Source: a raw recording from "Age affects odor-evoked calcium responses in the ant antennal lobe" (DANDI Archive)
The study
The authors image odour responses in the antennal lobe of living clonal raider ants (Ooceraea biroi), using general odorants and alarm pheromones at 3% or 48%. They ask whether odour coding differs between young, nurse-like ants (about two weeks old) and older, forager-like ants (about two months).

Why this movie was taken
It is one of many ant and odour trials in that comparison, not chosen for what it shows. A 61-day-old line B worker (ant 5, 11 January 2023) receives 3% isopropanol, triggered from 2.4 to 7.4 s. GCaMP6s, in Orco-positive olfactory sensory neurons, reports calcium in their axons in the glomeruli. Right antennal lobe; up is lateral, right is anterior, though the picture may be rotated or mirrored. Top row: mean of 4 planes 25-70 µm deep; bottom row: mean of 4 planes 85-130 µm deep, with separate contrast. Left: fluorescence. Right: change from the mean of the first 3 volumes (dark grey none, brighter a rise, black a fall). 40 two-photon volumes, 1.21 s apart, 0-47.18 s; 0.385 µm pixels. Only 8 of 33 planes are used, so some glomeruli are missed. Planes are aligned in x and y only; depth shifts can cause flicker or mottling, and bleaching slow dimming.

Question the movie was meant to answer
Does calcium in the antennal lobe change around the isopropanol stimulus, and if so, when and where?

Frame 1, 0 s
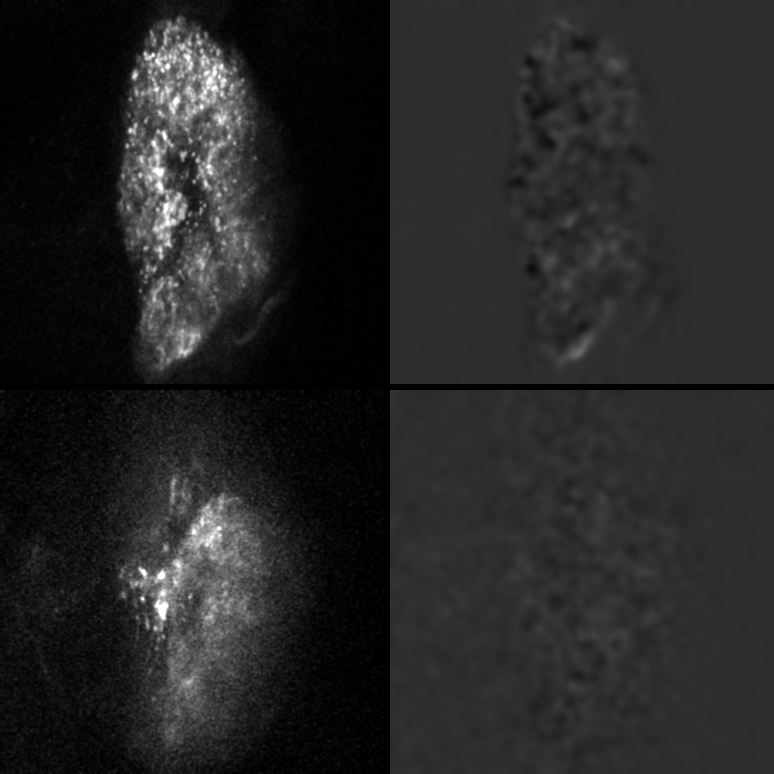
The antennal lobe is resting before the odour arrives, and its sensory axons already carry enough GCaMP6s signal to show its architecture. Olfactory sensory neurons on the antenna each send an axon into the lobe, where, in insects generally, axons sharing a receptor converge on one glomerulus and synapse with projection neurons and local interneurons. Orco is the co-receptor that forms odour-gated cation channels with odorant receptors. When those channels open, the neurons spike and calcium enters their terminals, so GCaMP6s here reports the lobe's input, not its output.

In the shallower planes, axon terminals pack the lobe with speckled neuropil around a darker core poor in labelled axons. In the deeper planes, dimmer neuropil lies beside intensely bright puncta, possibly axon bundles or swellings. Resting brightness reflects axon density and indicator level as well as calcium, so it does not by itself mark active glomeruli.

The change map shows only fine mottling and a thin bright crescent at the lobe's probable medial edge, more likely slight tissue movement than glomerular activity, since this volume is part of its own baseline. From about 2.4 s, 3% isopropanol will test which glomeruli, if any, receive odour-driven input in this forager-aged ant.

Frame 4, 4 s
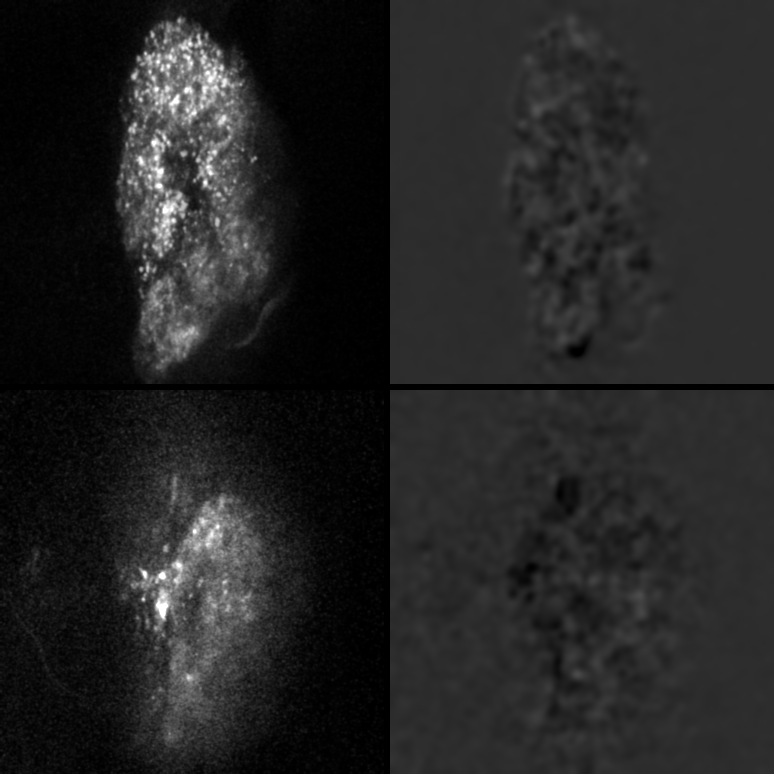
About a second after the isopropanol trigger, the sensory axons show no clear odour-driven calcium rise. In both depth ranges the change map holds only fine mixed mottling, with no compact, glomerulus-sized patch brightening. Odour travel to the antenna and the volume time of 1.2 s could hide a response that is just starting, so this does not yet show that the axons are unresponsive.

The strongest changes are losses, and tissue movement probably explains them. The medial edge of the shallow lobe has swung from brighter to darker, and the swing was already present at trigger onset, which supports the earlier movement reading. In the deeper planes, a paired axon-like streak beside the lobe has thinned to a single line and part of the bright puncta cluster has dimmed, while a faint thread outside the lobe has become more visible. Structures entering and leaving together fit a small depth shift better than inhibition of sensory neurons, though inhibition cannot be excluded.

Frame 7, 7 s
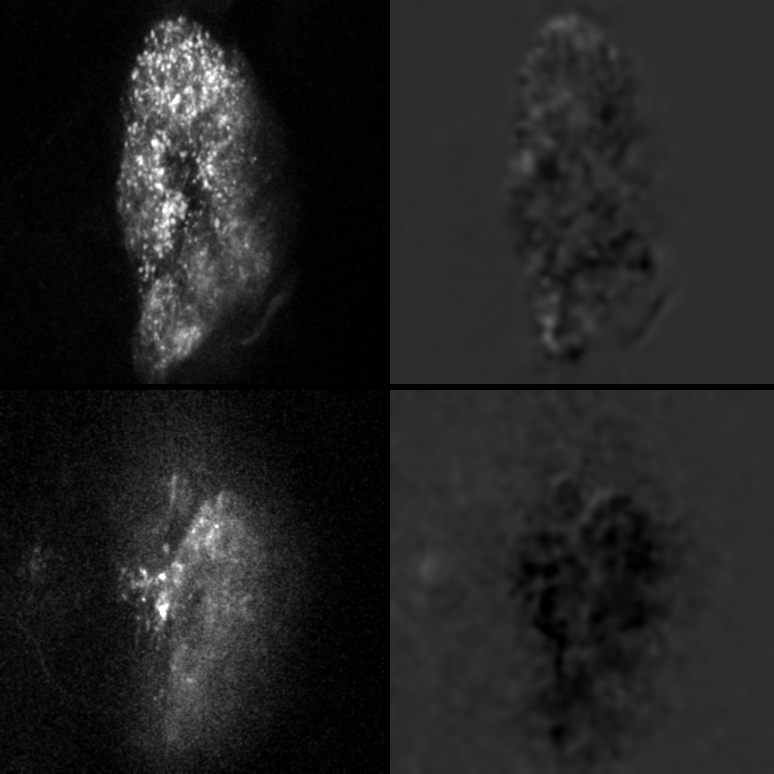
Two small calcium rises appear during the isopropanol pulse while signal falls across much of the deep lobe. At the medial end of the shallow lobe, a beaded strand about 9 µm across brightens from 5 s, peaks near 40% at 6 s and is already fading at 7 s. Its timing suits odour-driven input to part of one glomerulus, but the lobe's edge beside it darkens, so axons moving into the sampled depths could explain it too. A patch beside the core also reaches about 20% at 7 s, but it was climbing before the odour, which makes it the weaker candidate.

Outside the deep lobe, probably posterior to it, faint labelled branches brighten at 6-7 s. Branches in a similar place also brighten at about 5-8 s in other odour recordings of this study, so real calcium entry, evoked by odour or perhaps by the airflow change, is likelier than movement. Whether they are sensory axons is unknown.

The deep loss is weak at 6 s and deepens abruptly by 7 s, taking in both the neuropil and the bright puncta cluster. It follows no glomerular pattern and the thread beside the shallow lobe is displaced, so movement is a likely main cause. Odours can also lower basal firing and axonal calcium in Drosophila sensory neurons [PMC5676773], and local interneurons can inhibit their terminals [PMC4994068], so inhibition remains possible.

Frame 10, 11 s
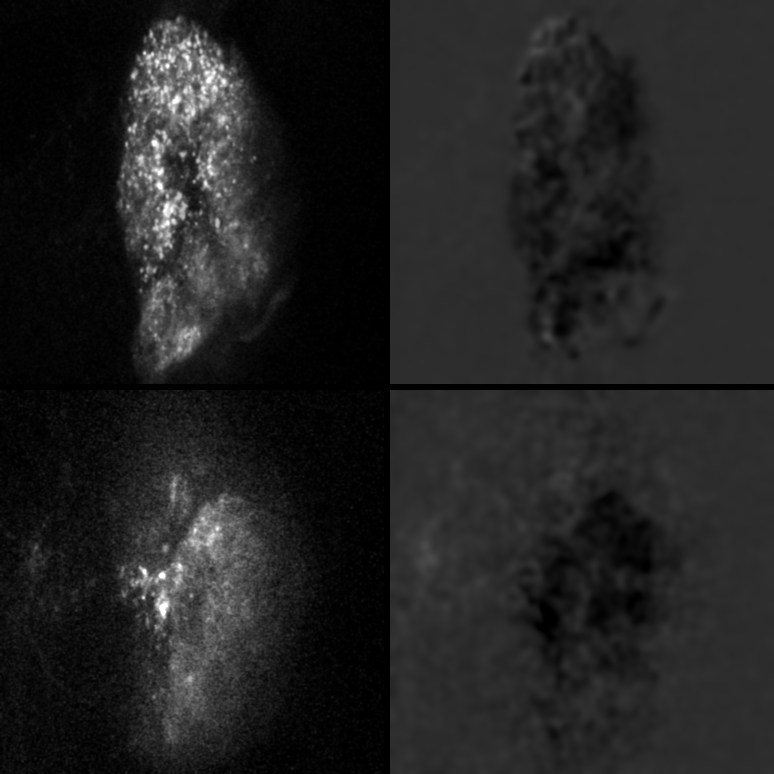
The labelled branches outside the deep lobe hold their calcium rise after the pulse, at roughly 40-55% above rest from 8 to 11 s, while the sensory axons in the lobe show neither a sustained response nor an offset rebound. The branches stay bright as the deep lobe's signal rises at 8 s and falls again at 10 s, so one shared depth shift does not explain both. Slow GCaMP6s decay or continuing activity could sustain the signal.

In the shallow lobe, the medial-end strand fades to about 8% at 8 s and to baseline by 10-11 s, and the patch beside the core also fades by 10 s. Both could be short-lived odour inputs, though slight displacement remains at least as plausible.

The shallow axons as a whole dim within one volume at 8 s, to about 6% below rest, and stay low; a band nearer the medial end weakens at 10 s and returns at 11 s. Bleaching should be more gradual than this step. The deep lobe is still about 10% below baseline almost 4 s after the pulse, with its medial part partly recovered and the lateral neuropil and puncta cluster low. Tissue movement probably accounts for much of this, but slow presynaptic inhibition could outlast the odour. GCaMP6s decay alone would not push signal below the pre-odour level.

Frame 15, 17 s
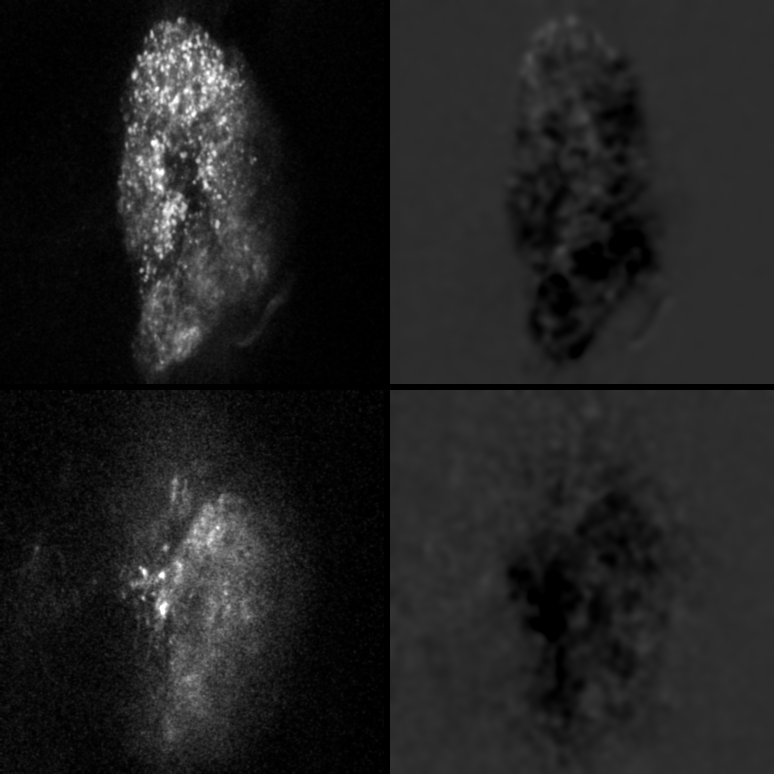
The branches outside the deep lobe end their calcium rise: they remain roughly 30% above rest at 12-15 s and return to baseline by 16-17 s. The deep lobe stays about 12% low over the same time, so the branches' signal has a time course of its own, as expected of an evoked response that decays over several seconds.

Within the lobe, the sensory axons show no compact calcium rise up to 10 s after the pulse; instead, signal loss in the shallow lobe concentrates toward its medial end. One rounded patch there darkens from about 13 s, and two adjoining patches nearer the anterior edge drop abruptly at 17 s, to about a third below rest. These losses are more glomerulus-like than the diffuse dimming before, so reduced tonic firing or local presynaptic inhibition becomes somewhat more plausible, though their lateness gives little reason to link them to isopropanol.

Tissue movement remains the likelier cause: a glomerulus sliding out of the sampled depths would also leave a rounded loss, the lateral rim brightens faintly as the medial end dims, and the thread beside the lobe stays displaced. Bleaching is too slow for the 17 s step. In the deep lobe, loss spreads through the puncta cluster at 17 s without a matching change across the neuropil, which fits uneven movement better than one lobe-wide shift.

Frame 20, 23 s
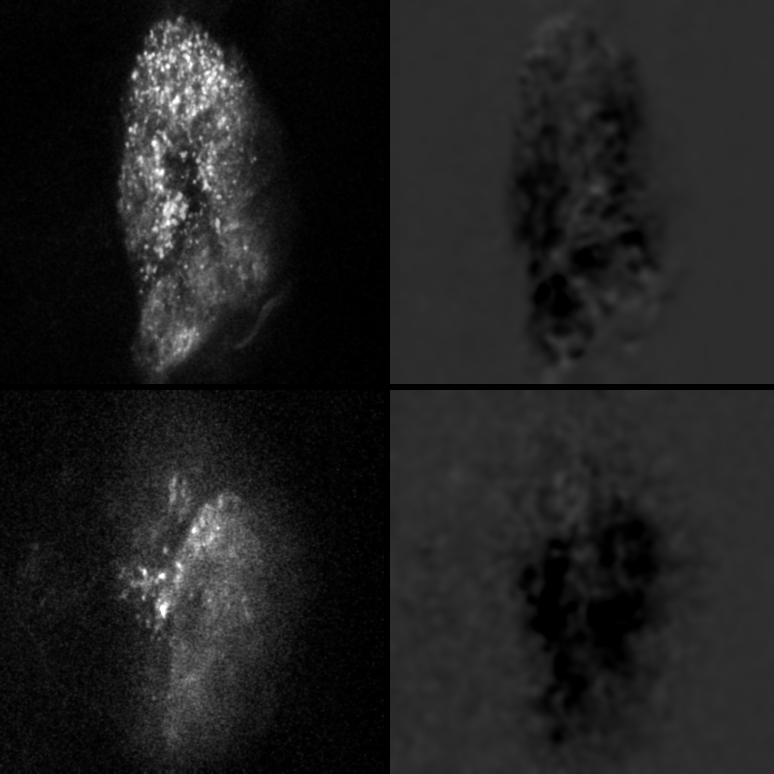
The sensory axons still show no compact calcium rise about 16 s after the pulse; the shallow lobe keeps local losses near its medial end while the deep lobe swings from volume to volume. Three rounded shallow losses are now distinct. The one at the anterior edge shrinks from about 36% at 18 s to about 19% at 23 s, while the central and medial ones stay about a quarter below rest. Lasting suppression of a few glomerular inputs therefore remains possible, but so does a lasting depth offset, because the lateral part of the lobe stays near baseline as a tilted tissue would.

In the deep lobe, loss in the anterior neuropil deepens at 21 s, eases within one volume at 22 s and returns at 23 s. Tissue moving through the sampled depths probably explains such broad, rapid swings better than slow presynaptic inhibition. The thread beside the shallow lobe supports this: its displacement signature is strong at 21-22 s and has nearly vanished by 23 s. The deep puncta cluster stays low throughout, so a sustained depth offset, bleaching or lower resting calcium could each contribute there. None of these changes is clearly tied to isopropanol.

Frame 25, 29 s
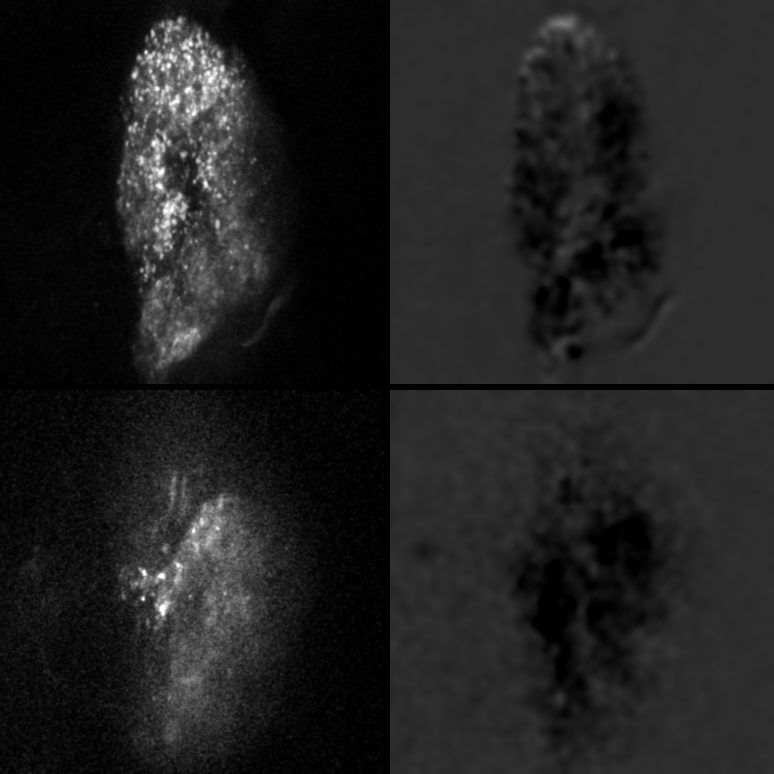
The sensory axons still show no compact calcium rise about 22 s after the pulse; the lobe instead fluctuates around a reduced signal. In the shallow lobe, the central and anterior losses deepen to about 30% at 24-25 s, shrink to about 15% at 27 s and then partly return by 28-29 s, and the medial loss also shrinks at 27 s. Neighbouring patches easing together within one volume point to the whole tissue moving rather than to several glomeruli changing their input. At 24 and 29 s the lateral rim brightens as the thread beside the lobe shows displacement, which fits the same reading.

In the deep lobe, the anterior neuropil is less reduced at 24-27 s, drops again at 28 s and remains low at 29 s, when the paired streak is resolved as two lines. Depth movement, perhaps from muscle or haemolymph pulsation, probably explains these reversals. The puncta cluster stays low throughout, so bleaching, a lasting depth offset or reduced resting calcium remain possible there. Nothing here is time-locked to isopropanol.

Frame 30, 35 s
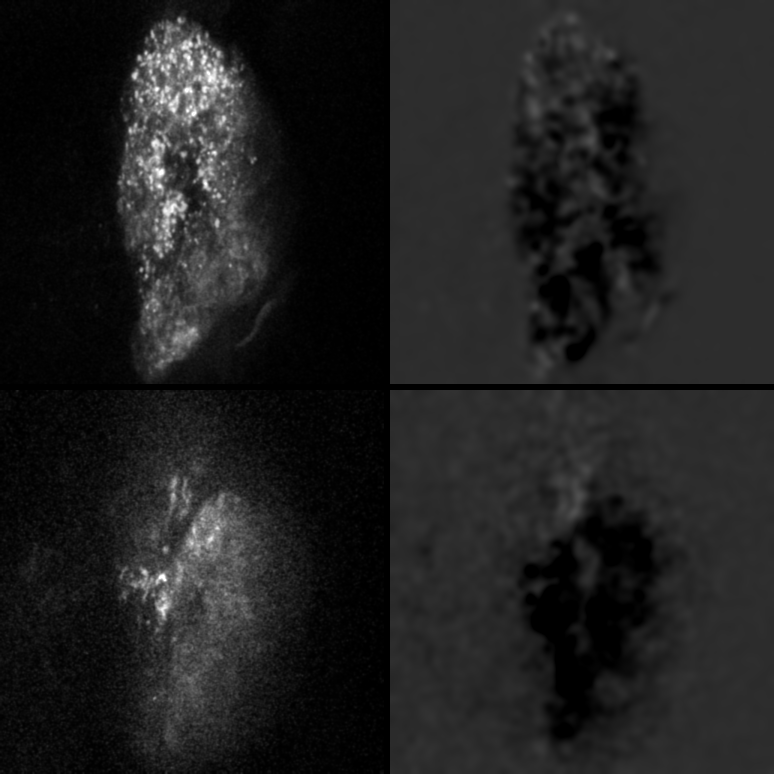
The sensory axons still show no sustained, glomerulus-like calcium rise up to 28 s after the pulse; instead, the deep loss, steady from 30 to 33 s, grows again at 34-35 s. It spreads through the deep neuropil and puncta cluster while the paired axon-like streaks just lateral to them brighten above baseline. The streaks could be carrying more calcium, but they also look thicker and better resolved, so axons moving into the sampled depths as neuropil moves out is the likelier explanation. This opposite change argues against bleaching or a general drop in firing as the sole cause.

In the shallow lobe, a patch near the anterior-medial edge rises about 40% at 33 s and falls to about 14% by 34 s, just as the neighbouring thread's displacement signature vanishes and returns. It therefore probably reflects movement rather than a late odour input. By 35 s, the small medial loss has extended into a curved band that follows the lobe's edge, which also fits shifting tissue better than suppression of one glomerulus.

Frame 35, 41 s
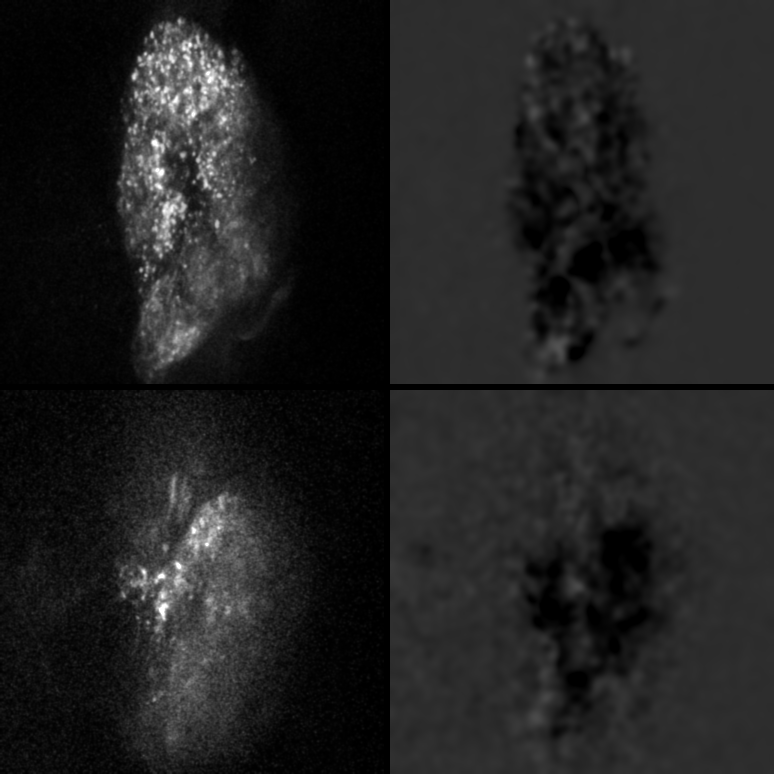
The deep sensory axons regain much of their lost signal, with no clear odour-driven calcium rise up to about 34 s after the pulse. The deep loss is broadest at 36 s, then shrinks from 38 to 41 s, leaving reduced signal mainly in the anterior neuropil and part of the puncta cluster. Bleaching cannot reverse like this, so it was not the main cause of the 33-36 s loss. Release from presynaptic inhibition could restore calcium, but returning tissue depth is likelier: more puncta become resolved between the cluster and neuropil as the lateral paired streaks lose their brightening and blur.

A small spot among those puncta rises slightly above baseline at 40-41 s, probably as axon swellings move into the sampled depths.

In the shallow lobe, the anterior-medial losses ease at 39 s but return at 40-41 s, while the curved medial band breaks up. The two depth ranges again change differently, fitting uneven movement better than one lobe-wide change in firing.

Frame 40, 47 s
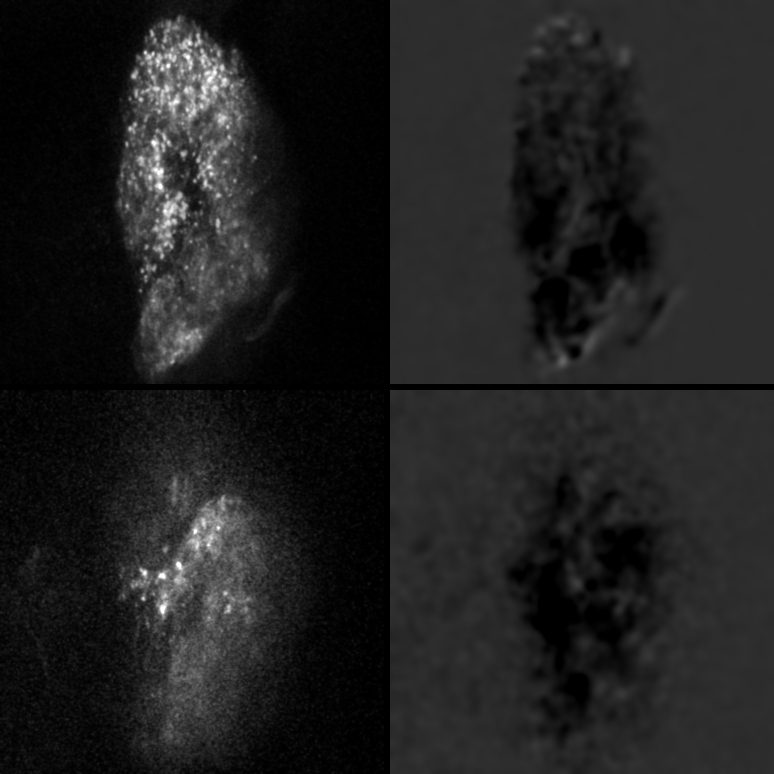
The sensory axons end the recording with no late calcium rise, about 40 s after the pulse, and signal remains below baseline in both depth ranges. In the shallow lobe, three rounded, glomerulus-sized losses toward the medial end persist from 41 to 47 s, at about 25-37% below rest. Lower tonic firing in those inputs is possible, but a lasting depth offset plus bleaching is likelier. Losses near the same sites also develop in this ant's other recordings, with isopropanol and with propionic acid, so they do not mark one odour. At 47 s the neighbouring thread shifts again and a thin bright line appears along the lobe's medial edge, so the tissue is still moving.

In the deep lobe, the anterior loss peaks at 42 s, eases at 44 s and deepens again at 46 s. By 47 s the puncta cluster and paired streaks have dimmed while a thread outside the lobe and a few anterior puncta become visible, again fitting axons exchanging through the sampled depths.

This trial therefore gives no secure glomerular response to 3% isopropanol. The brief medial-end strand at 5-8 s remains a candidate, and the branches outside the lobe gave the clearest stimulus-timed rise. Weak input masked by movement, or glomeruli in unsampled planes, could have been missed.

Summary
Olfactory sensory neurons send axons from the antenna into the antennal lobe, where GCaMP6s reports calcium at the lobe's input. In insects generally, axons sharing a receptor converge on one glomerulus, so an odour should brighten particular compact patches.

At rest (0 s), labelled axons form speckled neuropil around a darker core, with bright puncta beside the deeper neuropil. During isopropanol (2.4-7.4 s) no broad glomerular rise appeared. A small strand at the medial end of the shallow lobe rose from 5 s, peaked near 40% at 6 s and faded by 10-11 s; a weaker patch beside the core faded by 10 s. Faint labelled branches outside the deep lobe brightened by about half from 7 to 11 s and returned to rest by 16-17 s.

Signal in the lobe itself fell, abruptly by 7 s in the deep planes and at 8 s in the shallow ones. Deep loss later fluctuated: it eased at 25-27 s, was broadest at 36 s, partly reversed by 41 s and deepened again at 42 and 46 s. Shallow losses gathered toward the medial end from 13 s and formed rounded patches from 17 s that fluctuated but lasted to 47 s. Axon streaks brightened while neuropil dimmed (35 s), and the thread beside the lobe shifted repeatedly, so uneven tissue movement probably explains most of the losses, with bleaching contributing; reduced firing or presynaptic inhibition remains possible.

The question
This movie answers it partly. Calcium probably did rise around the stimulus, but mainly in branches outside the lobe. Similarly placed branches rise at about 5-8 s in the other recordings compared, including two other ants given 3% isopropanol, which favours a real response to odour or airflow. No blank-air trial was available to separate these.

In the glomeruli there was no secure response. The medial-end strand (5-8 s) has plausible timing, but no matching rise was seen in this ant's other 3% isopropanol recording, and movement could produce it. By contrast, 48% isopropanol in another ant raised calcium broadly through the lobe's neuropil from about 6-7 s, so a strong response should have been visible here.

The main change was a loss, starting at 7-8 s and continuing long after the odour. It overlaps the end of the pulse, so inhibition cannot be excluded, but similar losses in this ant's other trials make it a poor sign of isopropanol. Weak input could have been masked, or lie in unsampled planes, and one trial cannot show that this ant's glomeruli lack a response.

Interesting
1. Branches outside the lobe brighten at 6-7 s and decay by 16-17 s while the lobe stays dim. They could be Orco-positive axons with another target, or other neurons expressing the indicator, and could respond to odour, airflow or arousal. Confidence in a calcium rise is moderate to high, in its cause low. Test with blank-air trials, tracing and denser planes.

2. Rounded losses persist at medial sites in the shallow lobe from 17 to 47 s, while the lateral tip stays near baseline. Sensory neurons serving those glomeruli might lower their tonic firing, as odours can cause in Drosophila [PMC5676773], but tissue tilting through the sampled depths is likelier. Confidence in a neural cause is low. Test with no-odour trials, three-dimensional registration and a calcium-insensitive marker in the same axons.

3. Deep puncta far outshine the neighbouring neuropil even before odour. They could be axon swellings, bundles seen end-on or indicator aggregates. Their presence is certain, their identity is not. Test with high-resolution stacks, electron microscopy and strong odours, since aggregates should not respond.

4. The shallow lobe keeps a core poor in labelled axons throughout. It probably holds projection-neuron and interneuron processes, as in other insects, though Orco-negative input or trachea could also fill it. Confidence is moderate. Test with synapsin staining and dye-filled projection neurons.

